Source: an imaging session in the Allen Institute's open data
# Deep visual cortex in a mouse that answers with its feet

By the official score, this mouse could hardly see a picture change. It licked in time for 29% of real changes and for 24% of sham ones, in which the picture stayed the same. Its running wheel shows otherwise. The animal sprinted between attempts, and when the picture changed it often began to brake within a fifth of a second. The lick came about half a second later, frequently just too late to count.

That habit puts a tight clock on the cortex, and the excitatory cells recorded here, deep in the primary visual area, just fit inside it. They specify which picture is on the screen by 100 to 130 ms. By about 160 ms they show whether it differs from the last one, by prolonging a response that repetition would have cut short. The brake begins at about 180 ms. The size of the change signal also depends on two slower things: how many minutes have passed since that picture was last seen, and whether the mouse is running or resting.

## The circuit and the experiment

The primary visual cortex (V1) receives the retinal image by way of the thalamus. Its excitatory cells each respond to particular patterns in a small part of the visual field, and local inhibitory cells regulate how strongly and how long they fire. The deeper layers send output to other cortical areas and to subcortical centres that guide movement.

This Allen Institute session followed 171 excitatory cells in a 16-week-old male mouse. They lay 375 µm below the surface, roughly the top of layer 5, and carried the calcium indicator GCaMP6f, imaged 31 times a second. Calcium lags spiking, so the neural times given here are somewhat late.

For an hour, one of eight natural photographs flashed for 250 ms every 750 ms, with grey in between. The same image repeated until it changed. A lick 150 to 750 ms after the change earned water, while licking beforehand postponed the change. Occasionally a flash was skipped. The images were the mouse's newer set, seen in five earlier sessions, so they were no longer novel. Grey screen came before and after the task, and a short film came last.

Below, a "tuned cell" is one driven by the image currently shown, and its response is its rise in fluorescence 160 to 320 ms after onset. The "neuropil" is the surrounding mesh of axons and dendrites, whose glow pools many unseen neurons. That glow was strong here and has been subtracted from the cells' responses. All measurements come from this one session. Other work and guesses are marked as such.

## The brake reveals the decision

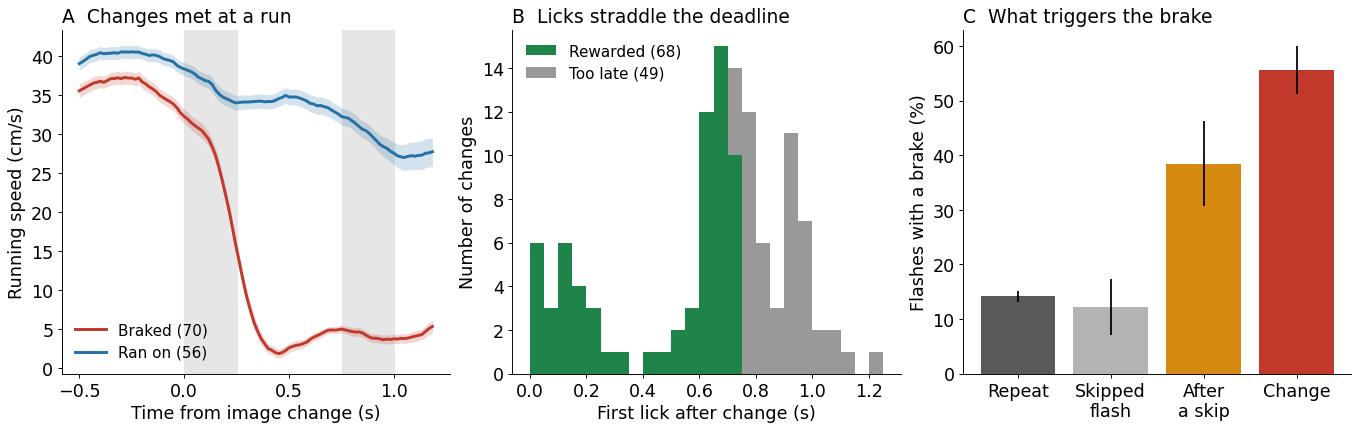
*Grey bands mark image flashes. Shading and error bars in all figures show standard errors.*

The mouse ran for 77% of the task. On 126 changes it was travelling faster than 25 cm/s, and its reaction was nearly all or none. On 70 it braked, losing at least half its speed and typically coming almost to a halt. On the other 56, which it had approached slightly faster, it ran on. A lick followed within 1.25 s on 65 of the 70 brakes and on none of the 56 other trials. Speed after changes first departed from speed after repeats at about 180 ms.

The licks that followed a brake had a median delay of 0.75 s, right at the deadline, and only 29 of the 70 brakes earned water. Over the whole session, 49 of the 169 scored misses were really late licks. Conversely, 24 of the 68 rewards went to a mouse that had already slowed or stopped and licked within 350 ms, probably as a lucky guess.

Guessing was part of its routine: during the first half hour it made an attempt about every six seconds. Even so, it braked for 56% of changes against 14% of repeats met at a run, at least three seconds after a lick. Sham changes, timed like real ones, drew 5 brakes in 17, too few trials to judge by. The likely explanation for the poor score is partly mechanical. This mouse stops before it licks, and stopping uses up most of the time allowed. The brake is therefore the better measure against which to judge the cortex.

## Small groups of cells name the image within 130 ms

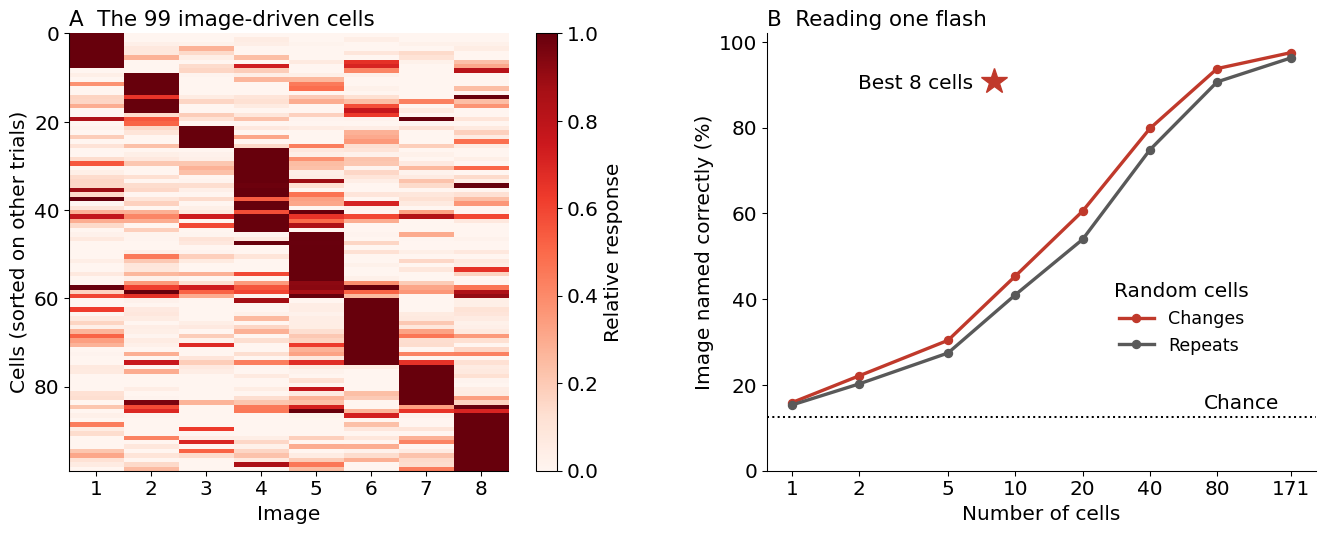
Of the 171 cells, 99 were reliably driven by at least one image, with a rise of 2% or more. Almost none would pass that criterion by chance. Most were narrowly selective: 59 responded to one image, 33 to two, and only 7 to more. Each image recruited 14 to 27 cells, about a tenth of the population. The remaining 72 cells were not blind, since 40 of them responded reliably to the film.

The whole population identified the image on 96% of single held-out flashes, where chance is 12.5%. On changes, ten random cells gave 45%, forty gave 80% and eighty gave 94%. Eight well-chosen cells, one per image, gave 91%. A downstream circuit with the right few inputs could do nearly as well as one sampling the entire field.

The information arrived abruptly. After a change, accuracy was 21% at 65 ms, 73% at 97 ms and 93% at 129 ms. The cells also rose in a consistent order. Strong responses reached half their peak at a median of 136 ms, with most between 97 and 197 ms, and that order held across separate halves of the trials (rank correlation 0.80).

This is the familiar sparse code of V1. It probably arises because a given photograph matches the preferred pattern of only a few cells well enough to carry them past threshold.

## Repetition cuts the response short

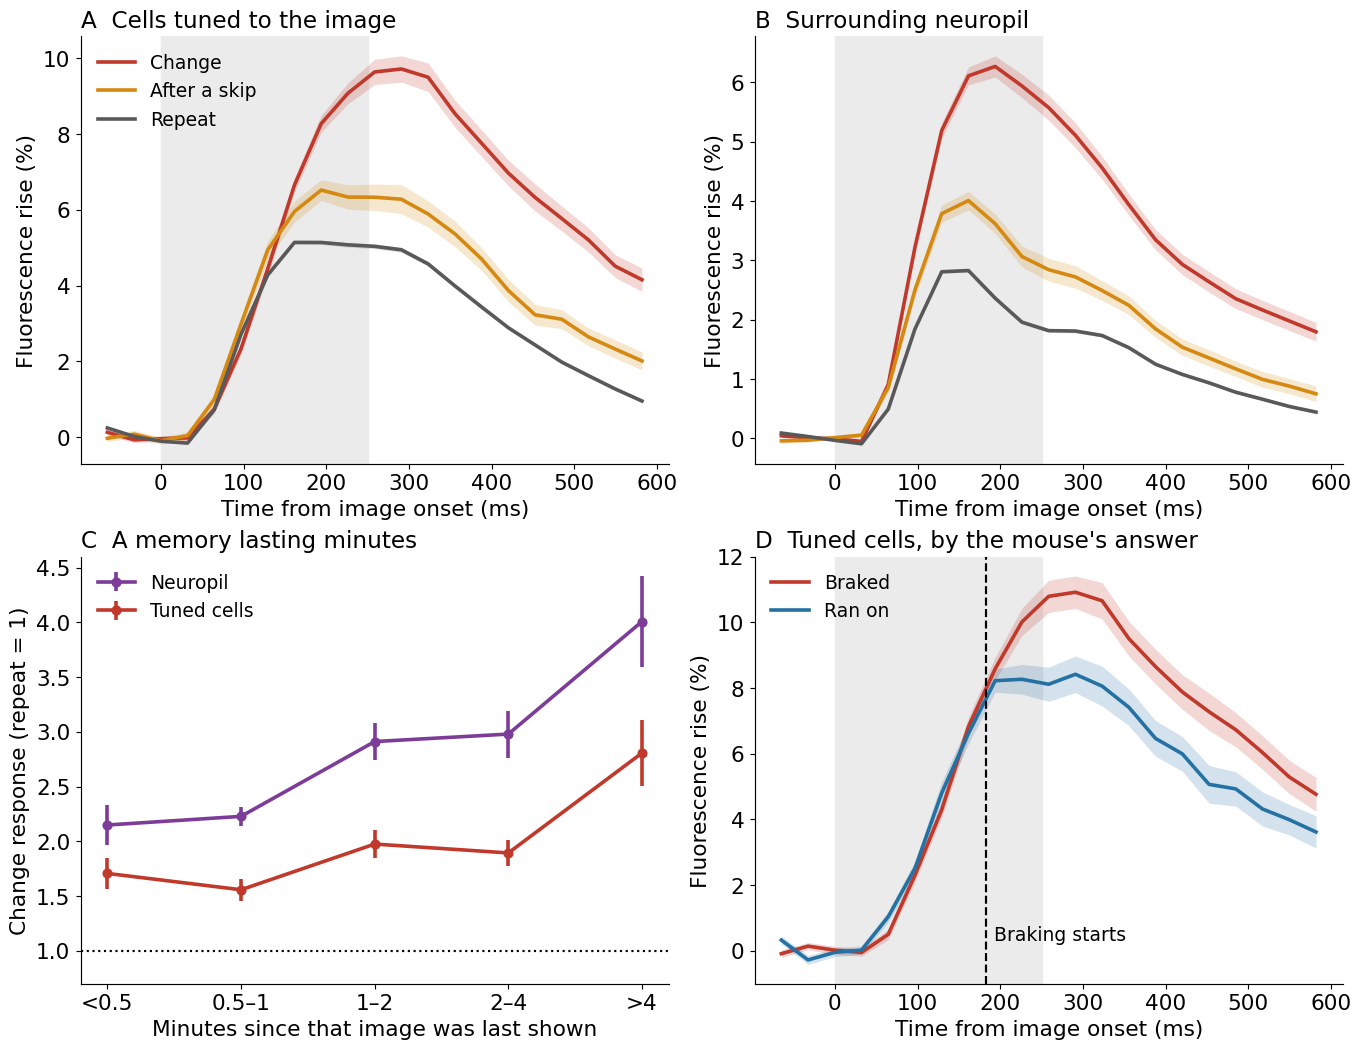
While the mouse ran, tuned cells responded 1.9 times as strongly to a change as to a well-repeated image (95% interval 1.8 to 2.1). The ratio is 1.6 after allowing for the fading glow of the previous flash, which masks part of each repeat, and about 4 if only large calcium transients are counted. The advantage wore off over a few showings: the second flash evoked 1.3 times the repeated level and the fourth 1.1 times. Of 148 responsive pairings of a cell and an image, 81 significantly favoured the change and only 3 favoured the repeat.

The surprise is in the timing (panel A). For the first 130 ms, tuned cells on average rose no faster for a change than for a repeat, reaching 4.4% and 4.3%, although some individual cells already leaned one way or the other. The repeated response then levelled off near 5%, while the change response kept climbing to 9.7%. The two were clearly apart by 160 ms. Because the indicator accumulates recent spikes, this suggests an opening burst that largely survives repetition, followed by firing that stays strong only if the image is fresh.

Accordingly, the third of responses that rose fastest on changes kept 62% of their size on repetition, whereas the slowest third kept 38%. This largely restates the same fact, since late firing is what makes a response slow. The early part of the response thus mainly reports which image is present, and the late part adds whether it is new.

The neuropil behaved differently (panel B). Its response was 2.8 times larger for changes, and the difference was present from 65 ms. Some elements of the circuit therefore register the change well before the average tuned cell does. One guess is that strongly driven cells fire their first spikes even with weakened input, while weakly driven neighbours drop out at once. The loss of those neighbours' excitation, or the arrival of inhibition, would then end the response early.

A skipped flash lets this adaptation recover a little. The next flash, although the same image, evoked 1.3 times the usual rise in tuned cells and 1.5 times in the neuropil. Allowing for the previous flash's glow, which has had longer to fade, leaves 1.1 and 1.3. The mouse was partly fooled too. It braked on 15 of 39 such flashes (38%), but on only 5 of 41 skips themselves (12%). Hu and colleagues (2021, PLoS Computational Biology) found the same pattern in the licking of mice on this task and reproduced it with a model built on depressing synapses. On that account, a skipped flash gives the synapses time to recover, and the old image briefly looks new.

## The circuit remembers an image for minutes

Recovery was far from finished when an image next came round (panel C). If the image had last been shown within 30 seconds, its return evoked 2.2 times the repeat response in the neuropil and 1.7 times in tuned cells. After an absence of more than four minutes, the figures were 4.0 and 2.8, although only 16 changes fell in that group. Other images had been flashing throughout the interval.

Change responses also shrank over the hour, but this does not explain the pattern. With session time, speed, pupil size and image allowed for, each doubling of the absence added 0.27 of a repeat response in the neuropil (p < 0.0001) and 0.09 in tuned cells (p = 0.01). The memory was specific, because the time since some other image had been shown predicted nothing. Nor did it detectably matter which image had just been replaced. The evidence is firmer for the neuropil: without the longest absences, the trend in tuned cells was no longer significant.

Behaviour leaned the same way. The mouse braked for 27% of changes to an image seen in the last 30 seconds and for 62% of the rest, an effect that survived similar controls.

The circuit therefore seems to hold at least two traces of an image, one that begins to fade within a second or so and one that lasts minutes. A slowly recovering depression of the synapses used by that image is a plausible basis for the second. Whether those synapses lie in V1 or earlier in the pathway cannot be told from here.

## The cells also signal changes that the mouse ignores

When the mouse ran straight through a change, the population still identified the new image on all 56 occasions. Tuned cells gave 1.8 times their response to repeats of the same image, against 1.9 when it braked. Up to the moment of braking, their response was no larger on braking trials and by one measure slightly smaller (panel D). It became larger only after about 220 ms, when the legs were already acting, and peaked about a quarter higher. That late excess could be feedback from the decision or a consequence of the movement.

The mouse's willingness changed far more than the tuned cells did. It braked for 88%, 55% and 40% of changes in successive thirds of the hour. Between early and late running periods, the tuned cells' change response slipped only from 2.1 to 1.8, although the neuropil's fell from 3.5 to 2.4. The images also differed in effect. The fifth stopped the mouse on 18 of 19 occasions and the fourth on 1 of 13. The two recruited similar numbers of cells, but the fifth drove nearly twice as much summed activity. Across all eight images, that relation was not significant.

Other results point to a link between cortex and choice. The neuropil response was already nearly 20% larger on braking trials at 100 to 160 ms, before the brake began. Large calcium transients summed over all cells were twice as big, though that measure extends into the movement. The early pattern across all 171 cells predicted braking with a score of 0.73, on a scale where 0.5 is chance and 1 is perfect. However, knowing the image alone also scored 0.73, and adding session time and prior speed gave 0.89.

The most economical reading is that these tuned cells supply evidence, and that circuits elsewhere decide whether to act on it as thirst and effort vary. A broader surge of V1 activity may tip that decision. This patch sees only part of the screen, so other patches may matter more for particular images.

## Resting halves the response within seconds

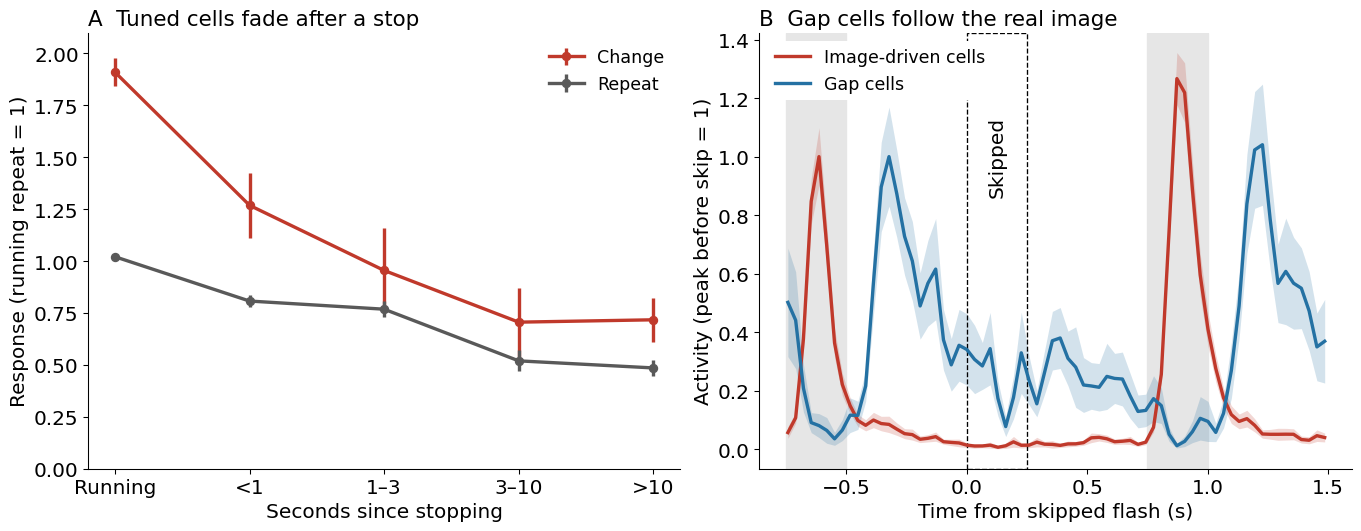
The tuned cells lost strength when the mouse stopped (panel A). Their response to repeats was about 80% of the running level within the first second of a stop, and about 50% after three seconds. These figures come from different kinds of stop. The first reflects brief halts, mostly to lick. The second reflects longer rests, nearly all in the last 20 minutes, during which the mouse also gave up answering. Stillness and disengagement therefore cannot be separated here. In the first second of renewed running, the response recovered and overshot by 10 to 20%.

The change response fell at least as much. Across 34 changes that arrived when the mouse had been still for over a second, it was 0.75 on the scale where a running repeat is 1, or about 1.1 counting only large transients. **A new image at rest drove these cells no more than an old image did during running.** Image identification fell from above 99% to 72%. A downstream circuit that detected changes with a fixed threshold on these cells would need to know the animal's state.

Running periods equally late in the session gave full responses, which argues against drift. Cells picked for responding at rest still responded nearly twice as strongly during running. Pupil size, a marker of arousal, did not account for the loss: resting responses were 0.50 with a wide pupil and 0.54 with a narrow one. Gaze shifted during the wide-pupil rests, which weakens that comparison, although allowing for eye position left the overall effect intact.

The cortex did not simply go quiet. At rest the neuropil response to repeats fell by only about 12%, and large transients summed across all cells became somewhat greater. What weakened was the selective response. The effect of running on total activity depended on the stimulus. It raised activity 2.5-fold during the film but had no consistent effect on a grey screen (0.6-fold before the task, 1.3-fold after).

Running is well known to amplify V1 responses. One proposed route is through VIP interneurons, which release excitatory cells from inhibition, although Pakan and colleagues (2016, eLife) showed that this account is incomplete during visual stimulation. In the long rests here, the response took a second or two to fall. That would suit a neuromodulator that outlasts the movement, but this is a guess.

## A second group of cells fills the gaps

Seventeen cells, a tenth of the population, became active in the grey interval after particular images (panel B). They were nearly silent while that image was on, and peaked a median of 230 ms after it disappeared. They produced 22% of all detected activity during the task. Eight followed just one image, while one followed all eight. Six were also driven in the ordinary way by other images.

Most of these gap cells lacked the preference for change that marks the image-driven responses. The median cell gave only 0.6 times its usual burst after a change, although one exception gave nine times. Nearly all needed a real image. When a flash was skipped, their burst failed to appear, so they were not keeping time with the rhythm. They are probably responding to the image's removal, either by rebounding from inhibition or because the return to grey supplies their preferred local contrast.

Skipped flashes themselves evoked very little, and the calcium transients during them carried almost no information about which image was missing. Only two cells showed a clear increase, with a few weaker cases. Both began to climb in every grey interval and, when a flash was skipped, kept climbing until the next image cut them off. This agrees with electrical recordings in the same task, in which visual cortex showed ramping activity but no response locked to the omission (Nitzan and Buzsáki, 2025, Science Advances).

## What the session suggests

In this mouse, deep V1 flags a new picture with little sign of holding the previous one in sustained firing. In the last 200 ms of the grey interval, its transients named that picture only 21% of the time. Instead, each image calls up its own small group of cells, and how long they keep firing depends on how recently that image was seen. The signal is strongest during running and persists when the animal runs on without acting on it.

The recording cannot show that these cells cause the brake. Their average change signal leads it by less than one imaging frame, and their projection targets are unknown. The brain also shifted by a few micrometres at each halt, so small fluorescence changes during braking deserve caution. Briefly silencing V1 between about 100 and 200 ms would test whether the prolonged response is what stops the mouse.

